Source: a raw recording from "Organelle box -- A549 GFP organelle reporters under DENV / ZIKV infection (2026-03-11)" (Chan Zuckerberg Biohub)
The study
Live A549 human lung adenocarcinoma cells, each well carrying one GFP-tagged organelle marker (six in all), were imaged in 3D every 6 h by spinning-disk confocal. Conditions were dengue virus, Zika virus and two uninfected replicate wells. Filming began a few hours after virus was added to the infected wells; the dose is not given.

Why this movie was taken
It is one of 17 uninfected control fields (wells A3 and B3) for this marker, to compare with 9 dengue and 9 Zika fields; this one is from well A3. Nobody chose it for what it shows. Left: GFP-tagged PNPLA2, a lipid droplet marker, as a maximum projection that may miss part of the cells' depth, reduced in size, gamma 0.7, fixed contrast; the brightest parts can saturate. Right: label-free phase of the same field, one plane. Scale 0.353 µm per pixel. Only 4 frames, at 0, 6, 12 and 18 h after the first, so cells can move, divide or detach unseen between them. Bleaching, drift and focus are not corrected.

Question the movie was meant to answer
Without virus, how do the PNPLA2-GFP signal and the cells' number, shape and position compare across 18 h, and does anything change?

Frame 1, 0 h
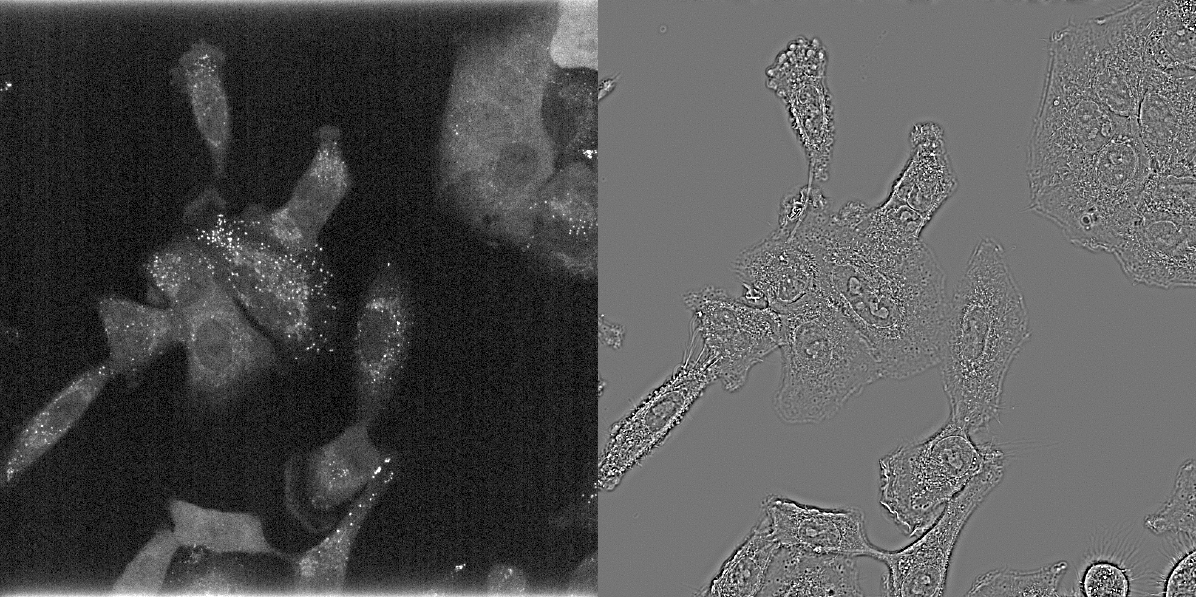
These A549 lung adenocarcinoma cells carry GFP-tagged PNPLA2, also called ATGL, the lipase that starts triglyceride breakdown. In other work, PNPLA2 exchanges between the cytosol or ER and the lipid droplet surface, where the co-activator ABHD5 boosts its activity and G0S2 restrains it; the fatty acids it frees can feed mitochondria, membranes or signalling. Puncta therefore report where the enzyme gathers, most likely on droplets, but not how fast it works. Dengue virus is known to draw on host droplets, partly by lipophagy (PMC8175637), so this uninfected field shows how much the marker and the cells vary without virus.

The culture is sparse, covering about half the field, with spread cells in small islands and spindle-shaped cells reaching into open space, as expected for motile, partly epithelial A549 cells. PNPLA2 already differs strongly between neighbours: one cell in the central island holds dozens of bright puncta, largely outside its nucleus, while the lower polygonal cell and much of the large island keep a mostly diffuse pool. The strongest diffuse pool fills one cell at the far edge of the large island. Differences in droplet load, tag expression or cell depth could each contribute. Near the lower edge, two rounded cells, one of them cut off by the edge, keep long radial fibres to the substrate. Such retraction fibres suggest mitotic rounding, though partial loss of adhesion produces similar fibres (PMC10165398), and early death is possible.

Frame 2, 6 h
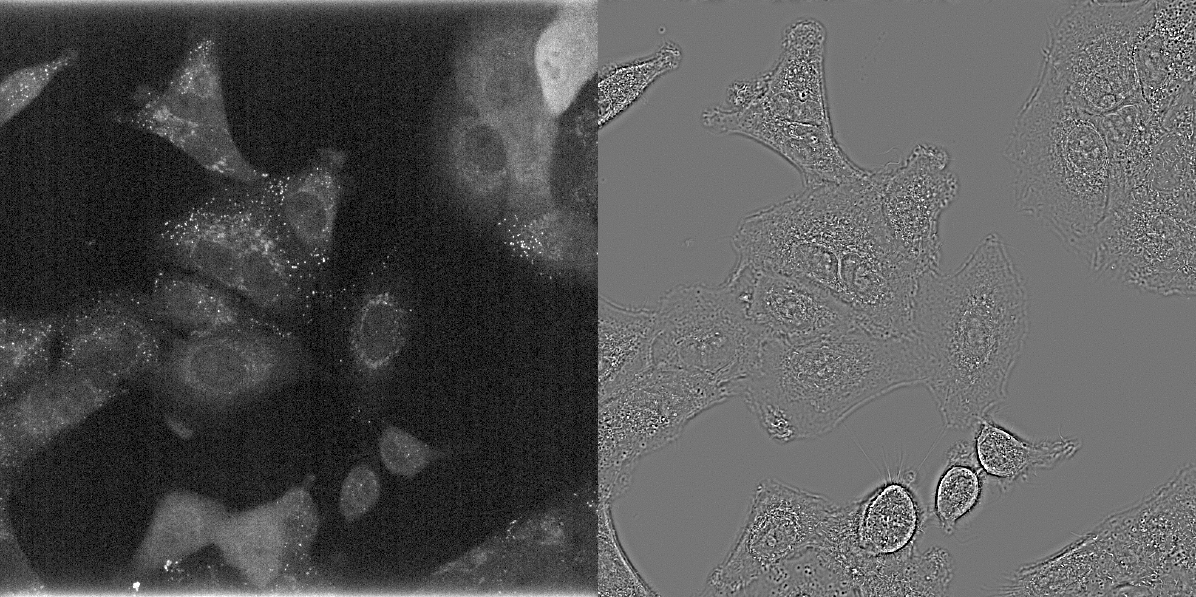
The culture keeps remodelling without virus: cells have moved, spread and probably divided, while PNPLA2 stays very uneven between neighbours. Where a polygonal cell and an elongated cell met below the central island, two small, compact cells now sit, still joined by a thin bridge and with matching diffuse PNPLA2. That makes recent daughters still respreading the likeliest reading, although two neighbours retracting cannot be ruled out. A third cell nearby has rounded up with radial fibres, probably for mitosis. Above the central island, two cells share a straight border where one spindle cell had been; they could be another daughter pair, or a neighbour may have joined it. The two earlier rounded cells are no longer seen, and spread cells now lie in that area. That fits completed mitosis, but their fate was missed.

The punctum-rich cell of the central island now shows two adjoining nuclei, where a single long nuclear outline of about 30 µm was seen before. Either its nucleus divided in the gap, or two overlapping nuclei have become easier to tell apart. Its puncta lie mainly along its outer margin, and the brightest have fallen to roughly a third in number while fainter ones remain. Droplet transport, droplets shrinking, less enzyme on each droplet or a depth change could explain this, so it is not by itself evidence of lipolysis. The bright, diffuse cell in the large island persists, supporting a lasting difference in tag expression.

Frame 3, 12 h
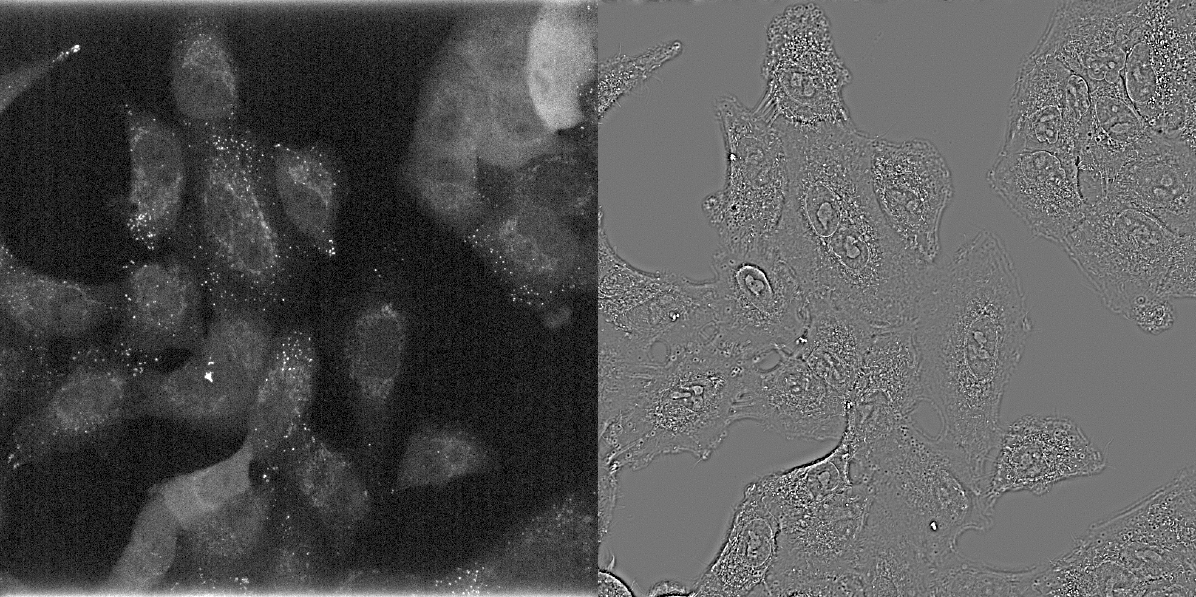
The uninfected culture becomes more crowded and connected as rounded cells flatten and neighbours migrate; cells now cover about 70% of the field, against just under half at 0 h. Spread cells now bridge the open gap between the central island and the lower group. The cell with radial fibres is no longer rounded there, and a broad, attached cell sits near the former compact pair. Respreading after mitosis would explain both, though the divisions and lineages were missed. A different cell, cut off by the lower corner of the field, now has a smooth rounded edge, so rounding may still be going on.

The central cell region with two adjoining nuclei has elongated but still shows no clear cell boundary between them. It could be binucleate, or two closely overlapping cells. Its PNPLA2 puncta are now scattered around the nuclei and into thin cytoplasm, while other cells hold them in clusters at one end. Droplet transport or cell reshaping could move them, and neither would show lipase activity. The cell's brightest puncta stay as few as at 6 h, so their decline has not continued.

The strongly diffuse cells in the large island and lower group remain bright, so expression differences persist for at least 12 h. One irregular, saturated PNPLA2 patch is too large for a typical droplet here, and similar patches were already present near the lower edge at 6 h; they may be clustered droplets, aggregated protein or debris.

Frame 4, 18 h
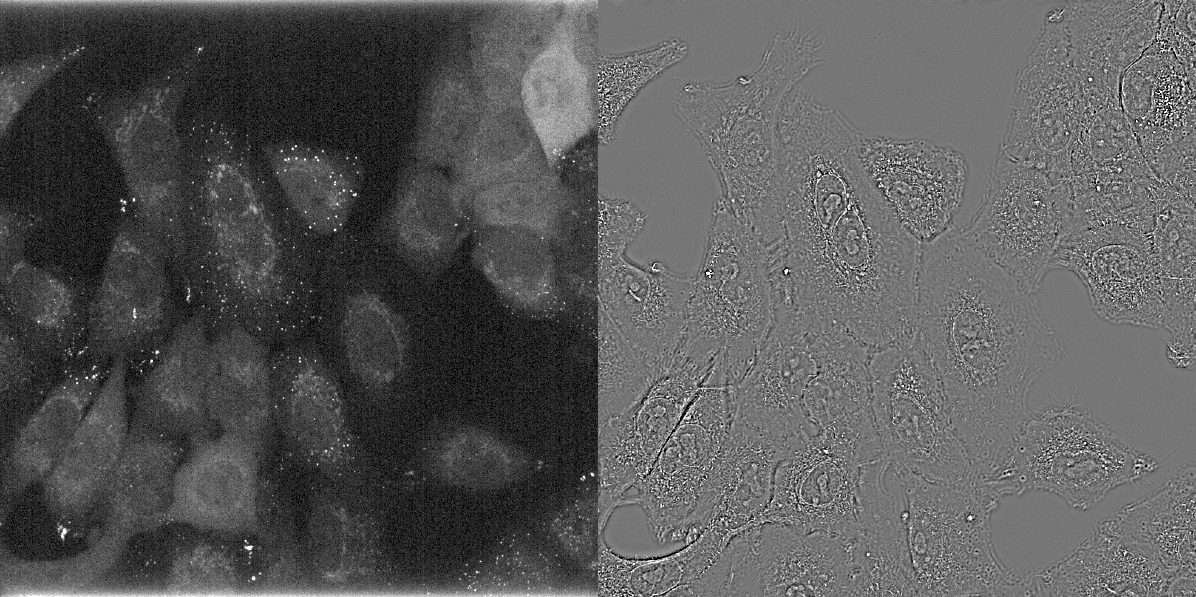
The uninfected culture keeps closing its gaps: cells now cover nearly 80% of the field, have filled most of the space in the lower group, and thin spread cytoplasm now links the central and large islands. Migration and flattening probably account for much of this. Division may also contribute, but no clearly rounded cell is caught in this frame. The lower group's bright, diffuse cells look dimmer, with a broad cell in their place. If it is one of them, spreading could have thinned its PNPLA2 pool, or expression may have fallen. Bleaching is a poor explanation, because the brightest cell, in the large island, has barely dimmed since 12 h.

The paired nuclei remain together inside one broad cytoplasm, which makes a binucleate cell more likely. PNPLA2 puncta still surround them, while the neighbouring triangular cell now has puncta along its broad outer margin rather than clustered at its lower tip. Several irregular bright patches are now scattered across the field, two of them drawn out into short streaks. Their origins cannot be traced, and loose, moving debris is at least as likely as droplets.

Across 18 h, then, crowding, cell shape and PNPLA2 position all change without virus, while strong differences between cells persist.

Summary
PNPLA2 (ATGL) starts triglyceride breakdown. Its GFP puncta show where the enzyme gathers, most likely on lipid droplets, while the diffuse signal is probably a cytosolic or ER pool. Neither measures lipolysis.

At 0 h, spread and spindle-shaped A549 cells form sparse islands over just under half the field. One central cell is rich in puncta, while several others carry mainly diffuse PNPLA2. Two rounded cells with radial fibres suggest mitosis. By 6 h, neither is seen, another has rounded up, and two compact cells joined by a thin bridge, with matching PNPLA2, are probably recent daughters. By 12 h, spread cells occupy these places and bridge the central and lower groups. By 18 h, cells cover nearly 80% of the field and thin cytoplasm links the central and large islands. Migration and spreading, probably with division, would explain this crowding.

PNPLA2 puncta also change place, from an outer margin at 6 h to around the paired nuclei at 12 and 18 h in the central cell. Cell-to-cell differences persist throughout.

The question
Partly answered. Without virus, the cells clearly change shape and position, and cover rises steadily (about 47, 58, 70 and 79%). A rough count of visible nuclei rises from about 25 to about 34, but cells may also have entered the field, and no complete division was captured. PNPLA2-GFP stays uneven at every time point. One strongly diffuse cell at the edge of the large island stays bright from 0 to 18 h, changing by about a tenth, so bleaching is small. The typical signal over cells also hardly changes, and no field-wide switch in PNPLA2 appears. Puncta per cell-covered area fall by about 30%, mainly because cells cover more area while the punctum total changes little. The central cell is an exception: its brightest puncta drop to about a third by 6 h and stay low, while fainter ones remain and its summed GFP changes far less. Weaker enrichment on droplets, smaller droplets and a change of depth cannot be separated. Three other uninfected fields also gain cover and lose punctum density. Four fields still cannot define the control range; all 17 need quantifying.

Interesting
1. The cell with the strongest diffuse PNPLA2 shows few distinct puncta, although in phase it is packed with coarse granules. Excess enzyme might have outgrown droplet binding sites or depleted the droplets, as ATGL overexpression does in fly border cells (PMC13539429). The granules may be other organelles, or droplets whose coat is hidden by bright cytosol. Confidence is low. Staining neutral lipid across GFP levels, with and without a human ATGL inhibitor such as NG-497 (PMC9011347), would test this.

2. Some cells gather puncta at one end, and the triangular cell has them at its lower tip at 12 h but along its broad outer margin at 18 h. Droplets may be repositioned as cells change polarity. The change is fairly clear, but its cause is not. Minute-scale imaging with a droplet dye, cell tracking and microtubule disruption could separate transport from reshaping.

3. Two nuclei stay together in the central cell from 6 to 18 h, making binucleation moderately likely. At 0 h the same cell showed one nuclear outline about 30 µm long with no visible division, so the nucleus may have divided without cytokinesis in the first 6 h, or two overlapping nuclei may already have been there; cell fusion is also possible. Membrane and DNA labels would test for a hidden boundary, and denser filming would show how such cells arise.

